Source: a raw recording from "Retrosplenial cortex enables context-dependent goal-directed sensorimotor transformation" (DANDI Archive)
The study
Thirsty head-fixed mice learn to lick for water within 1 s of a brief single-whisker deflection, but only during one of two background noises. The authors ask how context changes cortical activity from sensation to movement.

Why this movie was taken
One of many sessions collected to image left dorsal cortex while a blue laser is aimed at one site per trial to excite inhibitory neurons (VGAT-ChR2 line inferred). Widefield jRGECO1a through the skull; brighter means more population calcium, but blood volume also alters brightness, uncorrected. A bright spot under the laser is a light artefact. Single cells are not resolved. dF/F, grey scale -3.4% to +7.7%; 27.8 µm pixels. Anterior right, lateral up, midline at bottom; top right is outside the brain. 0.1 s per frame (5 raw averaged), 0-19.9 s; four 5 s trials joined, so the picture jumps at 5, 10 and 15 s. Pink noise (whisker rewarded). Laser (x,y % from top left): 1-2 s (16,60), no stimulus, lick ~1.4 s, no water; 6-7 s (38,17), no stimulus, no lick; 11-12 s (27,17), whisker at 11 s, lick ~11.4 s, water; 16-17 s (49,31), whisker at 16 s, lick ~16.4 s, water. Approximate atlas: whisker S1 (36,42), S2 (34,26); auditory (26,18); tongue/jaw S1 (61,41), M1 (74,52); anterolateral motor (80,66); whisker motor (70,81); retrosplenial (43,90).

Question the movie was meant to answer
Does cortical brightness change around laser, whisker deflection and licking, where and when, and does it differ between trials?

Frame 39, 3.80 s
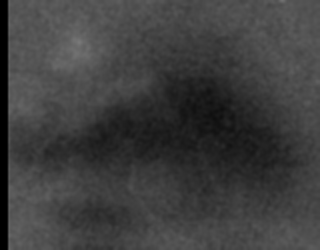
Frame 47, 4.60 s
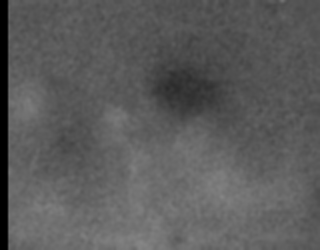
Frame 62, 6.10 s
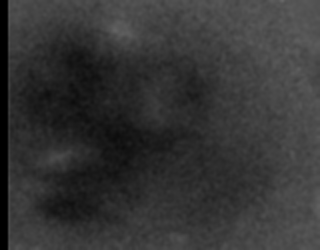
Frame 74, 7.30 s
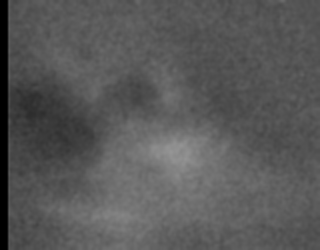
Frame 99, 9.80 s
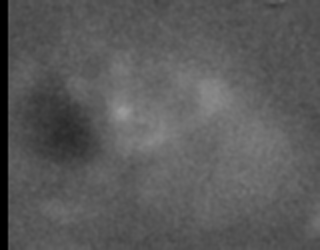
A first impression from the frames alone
A discrete somatosensory patch switches independently of its neighbours. Seen: about the same place is a weak active island inside the dark band (3.9 s), lights alone just after light onset (6.2 s), is bright beside a dark frontal arc (8.5 s), is the deepest dark focus (14.2 s), is mildly bright again (14.7 s), and is dark at 15.0 and 19.3 s. After licks it is a dim core inside a ring of activity (12.5, 17.6-17.7 s). Inference: one functional module, perhaps nose or lip cortex with its own sniffing or breathing input, is gated separately from whisker and tongue cortex. Part of the ring could simply be three active neighbours around an undriven area.

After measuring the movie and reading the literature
A face-touch patch flickers partly independently
A patch about a millimetre wide in the mouse's touch cortex, between the whisker and tongue/jaw areas, sometimes brightens or darkens differently from its surroundings and recurs in five calcium recordings from three mice, but much of its signal is shared with nearby cortex, and which face part it serves was not tested.

What cannot be claimed comes first. No nose or lip was stimulated and no face video or breathing was available, so the patch's body part, its input and any 'gating' are untested. A closer test also came out partly against independence: eight points 1.2 mm away predict 68% of the patch's held-out signal, and 56-91% across the five calcium movies.

What is seen is still real. Between whisker and tongue/jaw somatosensory cortex a local focus of the stated sign appears at 11 of 11 frames checked; at seven it differs from its surround by over 1%, while 3.9 s and the three post-lick dims are weak. Foci lie within about 0.5 x 0.8 mm. At 6.2 s the patch is not alone, light is on, and the focus is lower. After licks its core is still above baseline; it rises during licking in 5 of 5 calcium lick bouts, less than tongue/jaw and limb cortex.

Six distant regions predict only 45% of the patch, against 90% for tongue/jaw cortex, but limb cortex is as poorly predicted (48%), and the patch's centre-surround variability is ordinary. 'Partly independent' is fair; 'independently' is not.

ICA finds a component here in 5 of 5 calcium movies from three mice and 0 of 1 tdTomato, although map agreement ranges from 0.26 to 0.84. Local contrast is at least ten times smaller in tdTomato. Where a C2 whisker response can be identified (4 of 8 deflections in calcium movies) it lies 1.0-1.3 mm away. A frontal correlate exceeds chance in 16 of 20 calcium trials, only 2 of 4 in the main movie, and 1 of 4 in tdTomato. Pooled, tdTomato passes too, so this supports a mirrored sensory-motor map without proving it.

Could processing make this? Averaging, light smoothing and constant baseline subtraction would not produce a patch that changes sign within a second. But short excerpts, one control animal and no blood correction limit certainty, and 15.0 s is a splice frame. Sniff-band rhythm was not seen, with weak power to see it.

The best account is an ordinary face-map subdivision, perhaps several submodules, in anterior-whisker, nose or lip cortex (inference). The nearest opened paper, PMC10174627, already maps discrete, partly independent cortical domains and pairs whisker motor with barrel domains; PMC5328594 links barrel to motor cortex in spontaneous activity. The source paper uses other seeds and probably covers this spot as a grid site, without discussing it in the passages read. Left as new is only this patch's behaviour, especially its weaker rise in licking. Mapping nose, lip and anterior whiskers in the same mouse, with face video, would settle its identity.

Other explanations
1. Mixture of surrounding activity (the reader's refuter): the patch is mostly, not wholly, a weighted sum; 68% from a 1.2 mm ring in the main movie, 91% in rec_16214070. Against it as a full account: distant regions predict only 33-53%, and several light-free events stand out by over 1%. About 0.2 overall; about 0.6 for the post-lick ring, where the patch rises during licking but less than tongue/jaw and limb cortex in 5 of 5 calcium lick bouts.
2. Several submodules, such as groups of barrels, rather than one module: foci 0.7 mm apart, rec_16214105 component lower at (150,106). About 0.4; compatible with the main account.
3. Blood, movement or stray light: local contrast SD 0.08% in tdTomato against 0.94-2.20%. Only one control animal, no haemodynamic correction, and its frontal correlation is positive. About 0.07.
4. Laser effect: about 0.4 for the 6.2 s event; about 0.05 for the patch, which remains in light-off frames.
5. Filter or processing artefact: a DoG seed always gives a blob (tdTomato 0.19-1.05 mm2, calcium 0.69-2.33 mm2; ranges overlap). Unfiltered boundary peaks flank the patch in most, not all, calcium movies. Five-frame averaging and 0.8 px smoothing cannot make a millimetre patch change sign; a constant 25th-percentile subtraction shifts each pixel's zero, so an absolute 'dark' level in one frame is relative, but it cannot create changes over time. Short excerpts (20-30 s) may overstate how stable the map is. About 0.05.

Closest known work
Nearest: PMC10174627 (opened, passages): ICA of widefield calcium gives about 115 domains per hemisphere, tests independence from neighbouring domains (surrounds on average 0.15 less correlated than the centre domain), and clusters whisking motor with barrel domains in 6/7 mice during locomotion. Same: discrete, partly independent somatosensory domains and sensory-motor pairing. Left as new: only this particular patch's behaviour, in 5 short movies, including its weaker rise during licking.
PMC5328594 (opened, passages): spontaneous seed and spike-triggered maps link barrel to motor cortex through axonal projections; lists separate mouth, nose and barrel S1. Differs: no nose/lip switching in the passages read.
PMC7179949 (opened, passages): LocaNMF separates components within Allen S1 subregions; method parallel.
PMC8285666 (opened, passages): whisker-evoked suppression of tongue/jaw cortex; stimulus-locked and a different area.
PMC8514445 and PMC10645427 (opened, passages): nose, mouth and barrel field as atlas parcels.
Mohajerani 2013 (spontaneous motifs follow projections): cited in PMC5328594; searched, not found or opened.

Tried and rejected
Strong independence: not upheld; a closer ring explains 56-91% in calcium movies, and centre-surround variability is ordinary. Sniff-band rhythm: no distinctive peak, a weak negative because of 10 Hz sampling (5 Hz limit) and 2.8 s windows. C2 landmark from main-movie and rec_16214087 deflections: unusable, 4 of 4 peaks elsewhere. DoG-SD peak as patch centre: unstable, x 115-189. Frontal partner as proof of neural origin: not decisive, since tdTomato also passes when pooled. Post-lick core as true inhibition: not supported, above baseline.

